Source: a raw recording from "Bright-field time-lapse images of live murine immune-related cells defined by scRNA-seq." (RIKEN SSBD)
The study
The depositors filmed single live mouse cells, then isolated each with an automated cell picker and profiled it by single-cell RNA sequencing, which gave its type. One set covers three cell lines (T cell, leukemia, hematopoietic progenitor); the other covers primary blood CD4+ T, CD8+ T and B cells.

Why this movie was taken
It is one of many recordings pairing a cell's appearance over time with its sequenced type; it was not chosen for any event and may be uneventful. This cell was typed as leukemia line; the line's name is not given. The three lines were apparently imaged as a mixture (inferred from the file name). No treatment, stimulus or control is recorded; medium, temperature and substrate are unknown. Greyscale bright field, 20x objective, one focal plane: brightness is optical contrast and depends on focus, with no marker. 30 frames, 1 min apart, 0 to 29 min. The field is 32 x 32 µm, enlarged 4x from 100 x 100 px (0.08 µm per pixel as shown), so fine detail is limited. The crop appears re-centred on the cell in each frame, so travel across the dish cannot be read. Contrast is fixed; no frames were dropped or averaged.

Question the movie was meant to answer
What do the shape, outline and internal texture of this cell look like over 29 min, and do they change?

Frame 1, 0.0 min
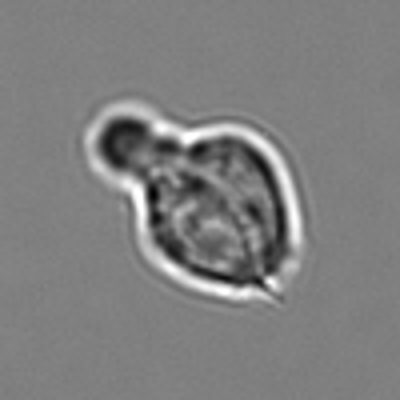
This is a single mouse leukemia-line cell, a blood cell that normally lives in suspension or only loosely attached. Its shape is set by the actomyosin cortex under the membrane: contraction rounds the cell and raises internal pressure, while actin polymerisation or local release of membrane from the cortex pushes out protrusions. The recording asks whether that shape and the internal texture hold or change over 29 min, with no stimulus recorded, before the cell is sequenced.

At the start the cell is strongly asymmetric rather than a resting sphere. Its body, roughly 12–14 µm across, carries a smooth, rounded lobe about 5 µm wide on a broad neck. The lobe lacks the body's granular texture, as expected of a bleb filled mostly with cytosol, though a uropod or a small attached cell or fragment could look similar. At the opposite end the body tapers to a fine spike, possibly a retraction fibre or filopodium. The cell therefore seems polarised, but one frame cannot say which end leads.

Inside, a rounded, pale-rimmed region may be the nucleus or a large vacuole. A curved line running from the neck toward the spike could be a nuclear edge, a surface fold, or a border between two overlapping cells. The continuous, sharp outline gives no sign of lysis.

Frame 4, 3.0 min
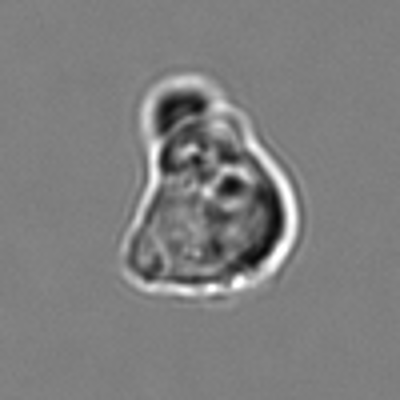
The cell is actively remodelling its cortex: between 0 and 3 min its outline changes every minute while its edge stays continuous. By 1 min the spike is gone, leaving a small, blurred projection at that end, and the body is nearly round, consistent with cortical contraction. By 2 min the body turns boxy and a thin-edged, rounded bulge rises beside the neck. By 3 min the cell is pear-shaped, with one corner of its broad end drawn out, probably the corner already standing out at 2 min. In that same minute the lobe swings about 40° round the body, so the cell has turned, rolled, or shifted its lobe across the cortex.

This speed suits pressure-driven blebbing, although actin-driven ruffling could contribute. Fine arcs now cross the bases of the lobe and the corner; they may be old cortex left behind as membrane detached, or overlapping folds. Blebs usually retract over 1–2 min (PMC4632591), so the lobe already outlasts a typical one. It now joins the body broadly, so a uropod-like extension is plausible, but attached material is not excluded.

The earlier neck-to-spike line vanished within a minute, making a border between two cells less likely. A dark, pale-rimmed body near the neck could be a vacuole or granule, or a surface fold.

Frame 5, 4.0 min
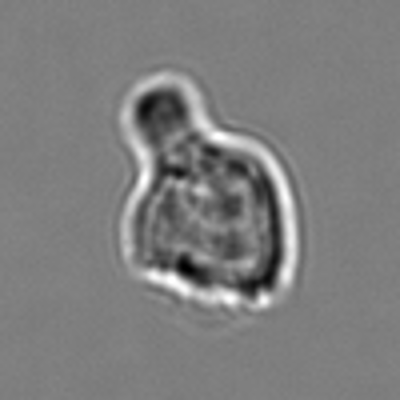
The cell has taken back its small protrusions while keeping its large lobe, so cortical tension now seems to differ between regions. The rounded bulge beside the neck has merged into a smooth shoulder and the corner at the broad end has flattened, consistent with actomyosin reassembling under bleb membrane and pulling it in. The neck has narrowed, perhaps by local contraction, making the lobe more distinct.

The sharp arc across the lobe's base has gone and granular texture runs up into the neck, so the lobe looks continuous with the cytoplasm. Its persistence through 4 min favours a uropod-like extension over a single short-lived bleb, although attached material remains possible.

The end opposite the lobe is now flat and ragged, with a faint arc bowing about 2 µm beyond it. This may be a thin lamella or shallow bleb, or only a diffraction fringe. The dark, pale-rimmed body has faded to a diffuse patch, which fits a fold or a vacuole leaving focus. Inner lines parallel to the sides could mark the nuclear edge.

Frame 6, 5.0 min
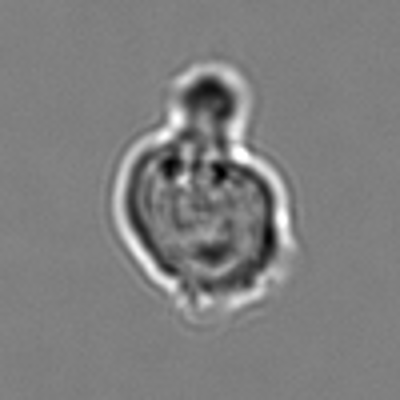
The cell is becoming more clearly polarised, with a contracted neck and lobe at one end and an active, probably thin margin at the other. The body has rounded up and its second shoulder has swelled, so the neck now meets it at a sharp angle on both sides. The lobe keeps its size but lies closer to the cell's long axis, through reshaping, turning of the cell, or both. Two dark spots flank the neck base, with streaks running between them. They could be a cortical fold or contractile ring seen at its sides, or paired vacuoles, and texture continuing into the neck again favours a uropod-like extension.

At the opposite end, the flat edge has become a blunt taper with small projections, and a blurred one has appeared on the adjacent flank. The faint arc now curves tightly around the tip, which fits shifting ruffles or small blebs, although a diffraction fringe could also follow it. That end is probably the front, but travel cannot be checked. A pale curve inside it may be the nuclear edge.

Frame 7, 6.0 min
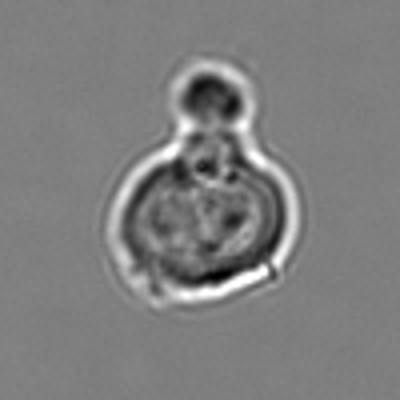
The cell has shortened along its lobe-to-margin axis and broadened across it, from roughly 11–12 to 13 µm, so the contraction has moved contents sideways rather than clearly shrinking the cell. The tapered end has pulled back into a broad, flattened edge, with small projections left at its two corners, perhaps retraction fibres or ruffle remnants. Its loss weakens my reading of that end as a stable front.

The lobe keeps its size, about 5 µm, while the neck base has widened into a cone and left the tightest constriction next to the lobe. Pressure from body contraction may be driving cytoplasm into the neck without inflating the lobe, although rotation or a focus shift could contribute. The paired dark spots are now an uneven cluster around a pale-rimmed body, which favours vacuoles or granules over a contractile ring. In migrating T cells the centrosome and most microtubules lie behind the nucleus, in the uropod (PMC2808253), so a cluster here fits a uropod without proving one. The broad oval beyond it is probably the nucleus; its dark patches could be nucleoli or overlying granules.

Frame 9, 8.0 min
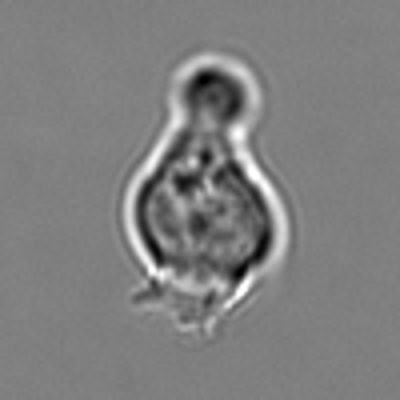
The cell has pushed out a thin, ragged sheet at the end opposite the lobe, most likely an actin-driven lamellipodium with ruffles. The protrusion began by 7 min as two low-contrast flaps at the corners, with a thick edge between them. By 8 min the flaps have gone and one sheet extends about 4 µm past the body, with a side spike that may be a filopodium or retraction fibre. Its irregular edge, weak halo and lack of granules fit a thin actin network better than a smooth, pressure-inflated bleb.

Meanwhile the body has narrowed from about 13 to 11 µm and lengthened, consistent with cortical contraction along its sides, though rotation could contribute. The lobe persists and the dark granules remain clustered toward the neck, strengthening the uropod interpretation. I was too quick at 6 min to discount this end as the front: it looks like a front that cycles between retraction and protrusion, although travel remains unreadable.

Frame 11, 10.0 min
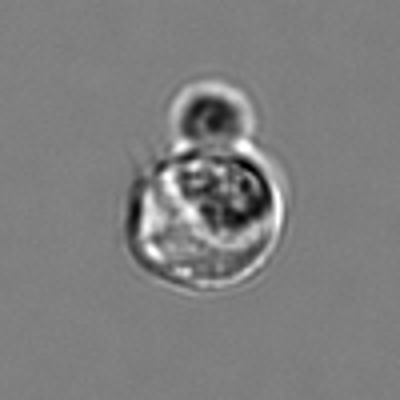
The cell has withdrawn its ragged sheet and then redistributed its contents within another minute. By 9 min the sheet is gone, leaving a blunt point on a rounded, evenly rimmed body, consistent with actin disassembly and cortical contraction.

By 10 min dark, granular material about 6–8 µm across is packed beside the neck, while the rest of the body is paler, with a weak, thin edge. The body's outline has not grown, staying about 12 by 11 µm, so no lamella has spread beyond the old margin. The dense cytoplasm has probably contracted toward the lobe inside much the same outline, leaving a thinner or organelle-poor region, perhaps a large bleb. A tilted cell could look similar. Fine projections at a notch in the flank resemble filopodia or retraction fibres. The lobe keeps its contrast, so a focus shift of the whole cell is unlikely. The weak, notched rim also leaves early membrane damage possible, which recovery would argue against.

The neck has shortened, drawing the lobe against the body, and a sharp dark border at its base again makes attached material harder to exclude.

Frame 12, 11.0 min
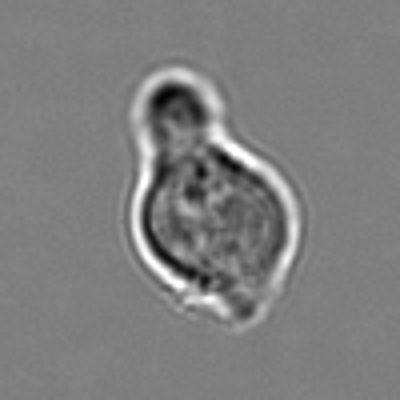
The cell has reversed its reorganisation within a minute, refilling the pale, thin-edged region and returning to a compact, flask-shaped body. A strong rim again surrounds most of it, and grainy texture fills the interior instead of being packed beside the neck. This recovery argues against the membrane damage I raised at 10 min. Because the body has not become smaller, cytoplasm probably flowed back into the pale region rather than the region being pulled in, although a change in tilt could also contribute.

The cell has lengthened from about 17 to 21 µm, partly by stretching its neck, and the lobe has swung about 20° to one side. The neck is now a continuous stalk that merges smoothly with body and lobe, and the sharp border at its base has gone. That again favours a uropod-like extension over attached material. Two dark granules or vacuoles lie just behind the neck, where the earlier cluster sat.

At the opposite end, a knob about 2 µm wide and a ragged fold beside it are probably a new ruffle or small bleb, or remnants of the 10 min rearrangement.

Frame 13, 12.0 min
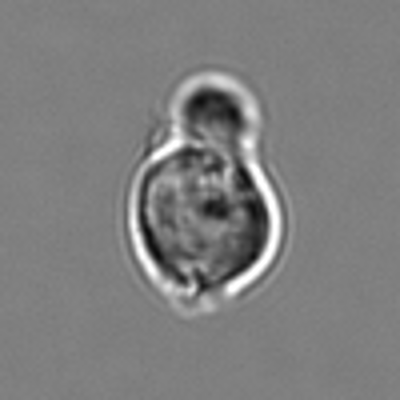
The cell has drawn its stretched neck back in and become more compact, about 21 to 19.5 µm long, while the lobe keeps its size. Contraction at the neck could do this, and foreshortening from a tilt could add to it. The lobe now meets one shoulder at a sharp notch and runs smoothly into the other, the reverse of a minute ago, so it has swung across the body or the cell has rolled about its long axis.

A pale arc again crosses the lobe's base and curves into the body. It has come and gone as the neck shortened and lengthened, which suits a cortical fold or the lobe overlapping the body. Attached material remains possible. The dark granules now include a clump about 2 µm wide near mid-body, so they have moved or been carried round by rolling, and their position is weaker evidence for a uropod than I suggested.

At the opposite end, the knob has gone, leaving a low, thin flap that is probably a small ruffle or its remnant. A faint fringe outside the notched shoulder may be another fine fold.

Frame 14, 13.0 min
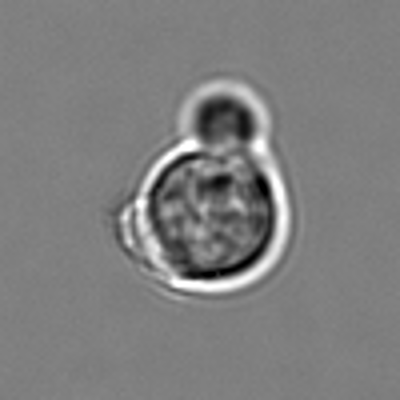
The cell has contracted into its roundest shape so far while moving its thin protrusion to a new site. Total length has dropped from about 19.5 to 17 µm, and the body is now a near-circle about 12 µm across with a strong, smooth rim, consistent with raised cortical tension.

The low flap opposite the lobe has gone. A fan about 7 µm long and under 2 µm high now hugs one flank, its layered edges suggesting actin ruffles, though a collapsing bleb could look similar. The lobe has barely moved, so turning of the whole cell cannot explain this: either protrusion restarted elsewhere or the cortex carried the flap round. My earlier placing of a lasting front opposite the lobe is therefore too strong.

The lobe, unchanged in size, has almost lost its neck, and the body's rim continues partly beneath it. This again leaves attached material possible. The dark clump, if the same one, lies about 2 µm nearer the lobe, through flow or rolling.

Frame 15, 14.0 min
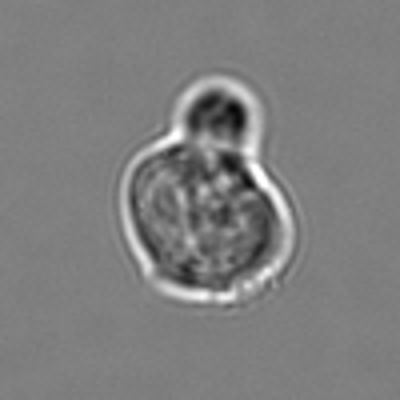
The cell has relaxed from its tight sphere and is spreading again, with the thin margin now on the opposite flank. The body has widened from about 12 to 13.5 µm, and its rim is thinner with less dark shading inside. This fits lower cortical tension and a flatter shape, though a small focus shift could contribute.

The layered fan has gone and the body bulges smoothly where it stood, so the cell either withdrew it or filled it with cytoplasm. Across the body, a smooth crescent about 2 µm deep lies outside a dark inner curve. Its lack of granules suggests a shallow bleb beyond the old cortex, or a lamella; its beaded, ragged lower edge favours actin ruffles there. Protrusion sites therefore keep changing within a minute, without a lasting front.

A pale line about 4–5 µm long now crosses the interior, perhaps a nuclear edge or fold. The lobe keeps its size but looks more mottled, so it may hold organelles, which weakens my first reading of it as a cytosol-filled bleb. The pale arc at its base persists, so attached material remains possible.

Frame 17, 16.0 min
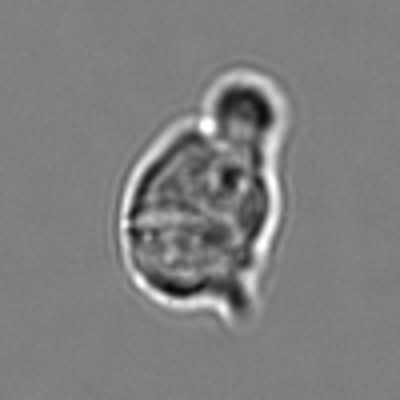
The cell has moved its activity to new cortical sites again, going from a rounded pear to a long, lopsided shape within a minute. By 15 min the crescent on one flank had filled or merged into a smooth edge, while layered ruffles appeared on the opposite flank near the far end. By 16 min these had gone and a tapered projection about 2–3 µm long stood at the far end. Its dark, blurred tip suggests a protrusion containing cytoplasm and partly out of focus, although a retracting tail is possible.

A shallow swelling midway along the flank on the lobe's side, bounded inside by a curved line, fits a small bleb over older cortex. A pale band now crosses the body to a tiny break in the opposite rim, perhaps a cortical fold or nuclear groove; without an indented outline, it gives little support for division.

The dark body near the neck gained a clear pale ring at 15 min and remains recognisable at 16 min, favouring a vacuole or granule over a fold. The lobe persists but has swung about 20° to one side, with a sharp notch, leaving its attachment unresolved.

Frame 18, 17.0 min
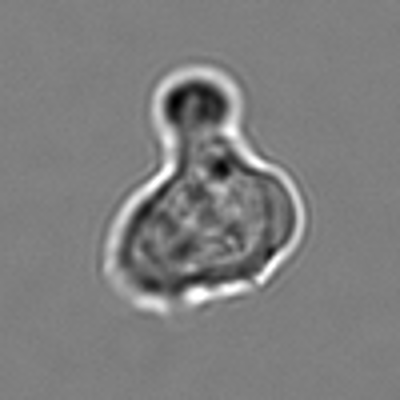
The cell has shortened its body along the lobe axis and spread it sideways, from about 12 to 15.5 µm wide, while total length stays near 20 µm. Contraction along that axis could push the contents outward, though rolling may add to the change. The tapered projection is gone, and the far edge is now flat with a broken, ragged rim. That fits a retracted protrusion with remaining folds or small ruffles, partly out of focus.

On the flank, the shallow swelling has become a smooth crescent about 2 µm deep outside a dark inner curve, strengthening the reading of a bleb over older cortex.

The lobe has swung back about 25°, reversing the previous minute. The dark granule or vacuole keeps its distance of about 5.5 µm from the lobe and swings with it, so this region moves as a unit. The neck has opened on both sides into a broad cone, its notch and basal arc have gone, and texture runs into the lobe, again favouring a uropod-like extension. The pale band vanished within a minute, which suits a cortical fold and weakens my nuclear-groove suggestion.

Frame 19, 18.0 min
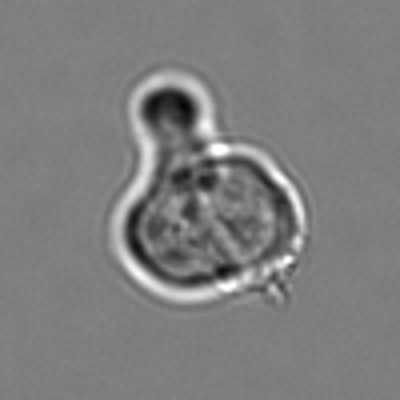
The cell has concentrated its surface activity at one corner while the rest of its cortex smooths and rounds, so tension and protrusion are again being redistributed locally. The flat, broken far edge is now mostly a strong, even curve, while a beaded margin with spikes about 1–2 µm long lies just below the former crescent. Small actin ruffles and filopodia fit this best, though retraction fibres or wrinkled membrane left by a shrinking bleb could look similar. The crescent has thinned from about 2 to 1 µm, consistent with cortex reassembling and pulling the bleb in.

One shoulder has swelled against the neck, restoring a sharp notch and setting the lobe to one side, while the other side stays smooth and texture still enters the neck. Two dark granules or vacuoles now sit side by side at its base, perhaps exposed by rolling.

A pale diagonal band has reappeared inside, reaching toward the ragged margin. A fold remains plausible, but I dismissed a nuclear groove too readily at 17 min.

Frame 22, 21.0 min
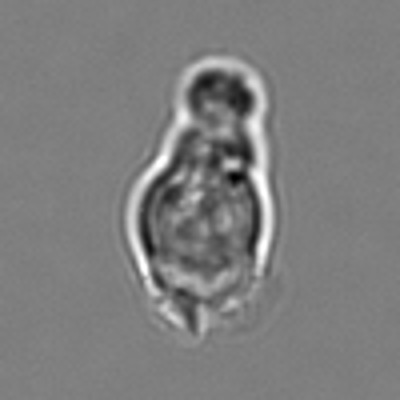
The cell has built a thin protrusion at one flank, then realigned its body with the lobe, becoming longer and more polarised. By 19 min the spiky margin had gone and a pale cap about 2 µm deep lay nearby. By 20 min a pointed, ridged sheet reached about 4 µm sideways while the body stretched across the lobe axis; actin polymerisation probably drove it. Within another minute the body narrowed to 11–12 µm and total length rose to about 23 µm, with folds and a thin sheet now opposite the lobe. The cell may have swung its existing front round, or replaced it; rolling could contribute.

Activity on one side from 18 to 20 min suggests a front can last a few minutes, longer than I allowed at 14 min. The dark granules stay near the neck throughout, and mottled cytoplasm fills its broad cone, strengthening the uropod reading.

The pale band vanished by 19 min, and a shallow dent at 20 min was gone by 21 min, so neither supports division.

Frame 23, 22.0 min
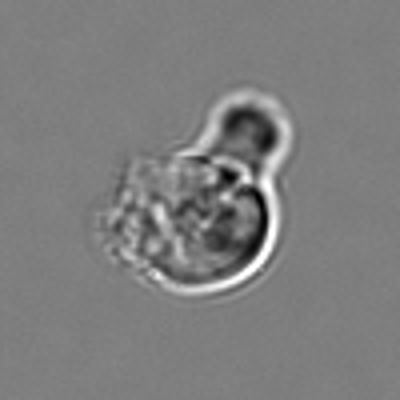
The cell has collapsed its elongated shape and spread a broad, thin sheet from one flank, while the opposite flank stays contracted and smooth. Overall length falls from about 23 to 17 µm as the body widens from about 12 to 14–15 µm. The sheet has a weak, ragged edge and ridged, mottled texture, which fits an actin-rich lamella with ruffles better than a smooth bleb. The folds opposite the lobe are gone, so the front has swung round or been replaced, though rolling could contribute. The weak rim could also mean local membrane damage, but similar thinning at 10 min recovered within a minute.

The lobe keeps its size and texture, but its halo is somewhat fainter than a minute ago, so it may have tilted slightly. A halo softer than the body's has been its usual appearance, as expected of a part lying at a different height. A sharp arc has returned at its base, beside the dark granule or vacuole. An overlap of lobe and body at different heights could produce this arc, so the continuous texture I stressed at 21 min does not settle whether the lobe is a uropod or attached material.

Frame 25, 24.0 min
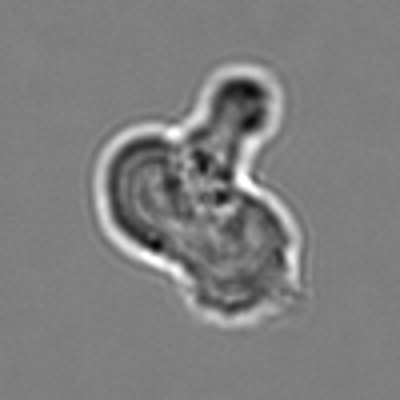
The cell has taken in the broad sheet on its flank and rebuilt a thin margin opposite the lobe, so its front has moved or been replaced again. By 23 min only a beaded rim remained on that flank, while a ragged sheet about 2–3 µm deep stood opposite the lobe, and the cell had lengthened from about 17 to 21 µm. By 24 min the old site is a smooth, strongly rimmed swelling, which fits sheet withdrawal and cytoplasm refilling the region. This recovery argues against the membrane damage I raised at 22 min. The margin opposite the lobe persists, wavy and with a corner spike, as expected of ruffling actin.

The body now stretches obliquely, with a shallow indentation on one side and the notch at the neck base on the other. Because one of the two is simply where the neck joins, contraction around the middle is possible rather than shown, and nothing here indicates division. Arcs inside the swelling could be a nuclear edge or optical fringes.

The lobe's basal arc remained at 23 min but has now gone, and a granule cluster extends into an open neck. That again favours a uropod over attached material.

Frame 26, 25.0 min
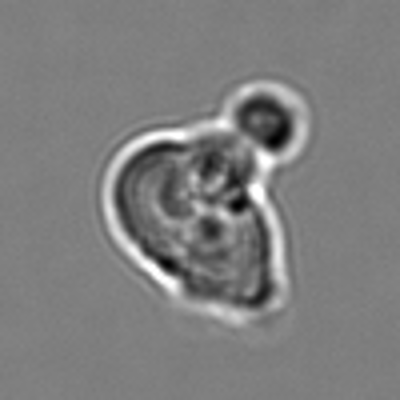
The cell has drawn its neck into the body, leaving the lobe as an almost complete sphere about 5 µm across against one shoulder. Where an open neck stood a minute ago, a dome with a weak rim now covers the granule cluster, and a pale border separates it from the lobe. Cortical contraction could have pulled the neck contents back and tightened a narrow waist. Tilting of the lobe could exaggerate this border. It reopens the possibility of attached material, but the border has come and gone before, so it does not show that the lobe has separated.

The ragged sheet and corner spike opposite the lobe have largely withdrawn, leaving a blunt corner with a faint fringe that may be a thin remnant. The flank indentation has mostly smoothed out, while the notch on the other side remains only where the lobe meets the body, which argues against division.

A dark spot about 1.5–2 µm across with a pale surround now stands out mid-body, probably a vacuole or granule brought into focus or moved by the contraction.

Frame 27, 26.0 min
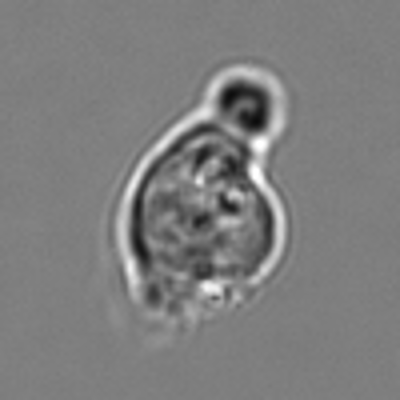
The cell has thrown out a new ragged sheet opposite the lobe and straightened its body behind it, lengthening from about 19.5 to 22 µm. The margin I described a minute ago as withdrawing has been rebuilt there as a wider, mottled fringe about 3–4 µm deep, where the strong body rim gives way to thin folds and fine projections. Actin-driven ruffling fits this better than a smooth bleb; the weak rim has recovered after similar episodes, so damage is less likely.

The swollen flank has flattened while the opposite flank has rounded out. Cortical contraction on one side could push cytoplasm across, though rolling could look similar. The arcs inside the swelling vanished with it, favouring optical fringes or folds over a nuclear edge.

The mid-body dark spot persists but is smaller and less clearly ringed, consistent with a granule or vacuole shifting in focus. The body's dark rim now runs beneath the lobe, whose outer edge joins one flank smoothly but meets the other at a notch, leaving its attachment unresolved.

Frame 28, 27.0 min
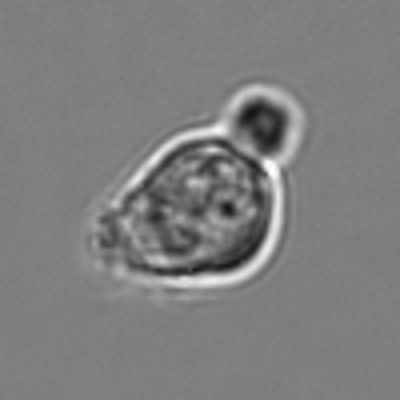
The cell has gathered its broad ragged front into a small projection and tightened the rest of its cortex, shortening from about 22–23 to 20–21 µm. Where folds edged the end opposite the lobe a minute ago, a strong, smooth rim now runs, with only a faint fringe outside it that may be leftover sheet. A mottled knob about 3–4 µm wide remains at the tapered end, probably an actin ruffle or retracting margin, since a simple bleb should look smoother. The front has swung further round than the lobe, so whole-cell turning explains only part of the shift. The rim's recovery again argues against damage.

The shoulder beside the lobe has filled out, so the body's dark rim now passes beneath the lobe with a notch on both sides. This leans toward attached material, though a contracted neck or a lobe lying at a different height could look the same. Its halo, softer than the body's, is no different from a minute ago and so gives no sign of a new tilt.

A dark granule or vacuole near the lobe has become sharply ringed in almost the same place, while the mid-body spot has faded, consistent with small focus shifts.

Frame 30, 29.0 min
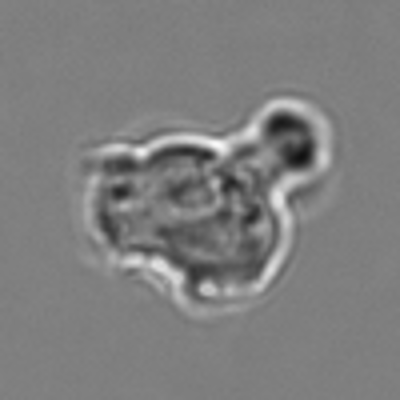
The cell has turned a small, thin front into a broad, cytoplasm-filled extension while reopening its neck. By 28 min the body was a smooth oval of about 14 by 11 µm lying along the lobe axis, with dark ridges and a pale sheet about 4–5 µm deep opposite the lobe, consistent with actin-driven ruffling. By 29 min a blunt extension about 9 µm wide occupies that side, with granular texture inside. Cytoplasm probably flowed behind the advancing margin as the cortex relaxed, although rolling could contribute. On the adjacent flank, a smooth crescent about 2 µm deep lies outside a beaded inner edge, suggesting a new bleb over older cortex.

Mottled material bridged body and lobe at 28 min and now fills a wide neck, with dark granules at its base. My lean toward attached material at 27 min therefore looks wrong; a uropod-like extension is likelier, though unproven.

Over 29 min the outline and texture change almost every minute, while the lobe persists. I see neither lysis nor completed division, only an intact cell that repeatedly moves its protrusions.

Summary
This leukemia-line cell shifts its shape by balancing contraction of its actomyosin cortex against local protrusion, probably both actin-driven ruffles and pressure-driven blebs. At 0 min it is already asymmetric, with a granular body about 12–14 µm across and a rounded lobe about 5 µm wide. From 1 to 6 min small bulges and points appear and retract, mostly within a minute or two. A ragged, lamellipodium-like sheet spreads opposite the lobe at 8 min and is gone by 9 min. At 10 min the dense contents pack beside the neck inside much the same outline, and they spread out again by 11 min.

The body is roundest at 13 min, then protrudes from changing sites. Activity stays on one side from 18 to 20 min, the cell stretches to about 23 µm at 21 min, and a broad sheet opens on a flank at 22 min. Further sheets come and go from 23 to 28 min, and a granular extension fills by 29 min. The lobe persists throughout. Thin, weak margins at 10 and 22 min recover, arguing against lasting membrane damage. Neither lysis nor completed division is seen.

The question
The cell's shape and outline clearly change, almost every minute: flask-like at 8 min, rounded with a lobe at 14 min, broad and ragged on one flank at 22 min, lopsided at 29 min. Its interior stays granular, but dark granules or vacuoles and pale bands shift, partly through focus and rolling. The lobe keeps its size, about 5 µm, within what this resolution can tell.

The movie therefore answers the descriptive question clearly for outline, but only partly for texture, because one focal plane and coarse detail leave the nucleus and granules unidentified. It cannot prove that the lobe is a uropod rather than attached material, or show whether the cell migrates. Of three other leukemia-line cells from the same set, one also carries a persistent lobe opposite shifting ragged sheets, while two stay nearly round. This behaviour therefore recurs in the line but is not shared by all its cells; four cells cannot say how common it is.

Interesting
1. The lobe outlasts every other protrusion, and dark granules usually lie near its neck. In the similar sibling cell the lobe bends, lengthens and merges broadly into the body, as a cell's own tail would. It could be a uropod: in migrating T cells the centrosome and most microtubules lie there, behind the nucleus (PMC2808253), and some chronic lymphocytic leukaemia cells polarise spontaneously in culture (PMC7010256). Confidence is fairly high that the lobe belongs to the cell, moderate to low that it is a uropod. Membrane and nuclear dyes with z-stacks, plus ERM-protein or CD44 and centrosome labelling, would test this; cytoplasmic photobleaching would test continuity.

2. Fronts form and collapse within minutes, despite the persistent lobe. Rear identity may be more stable than front identity, perhaps without a guiding cue or firm adhesion. The switching is clear, its cause a guess. Live actin imaging with Arp2/3 or myosin inhibition, on adhesive and non-adhesive substrates, would separate ruffles from blebs.

3. The lobe's direction from the body turns by a net 110° or so, but not steadily. It swings about 60° from 2 to 5 min, goes back and forth by about 20–30° between 10 and 21 min, then turns about 45–50° further by 29 min with brief reversals. The cell may be steering or rolling, or the lobe may shift over the cortex; steady drift alone would not explain the reversals. Confidence is high for the turns, low for their cause. Uncropped tracks with neighbouring cells and beads would distinguish these.

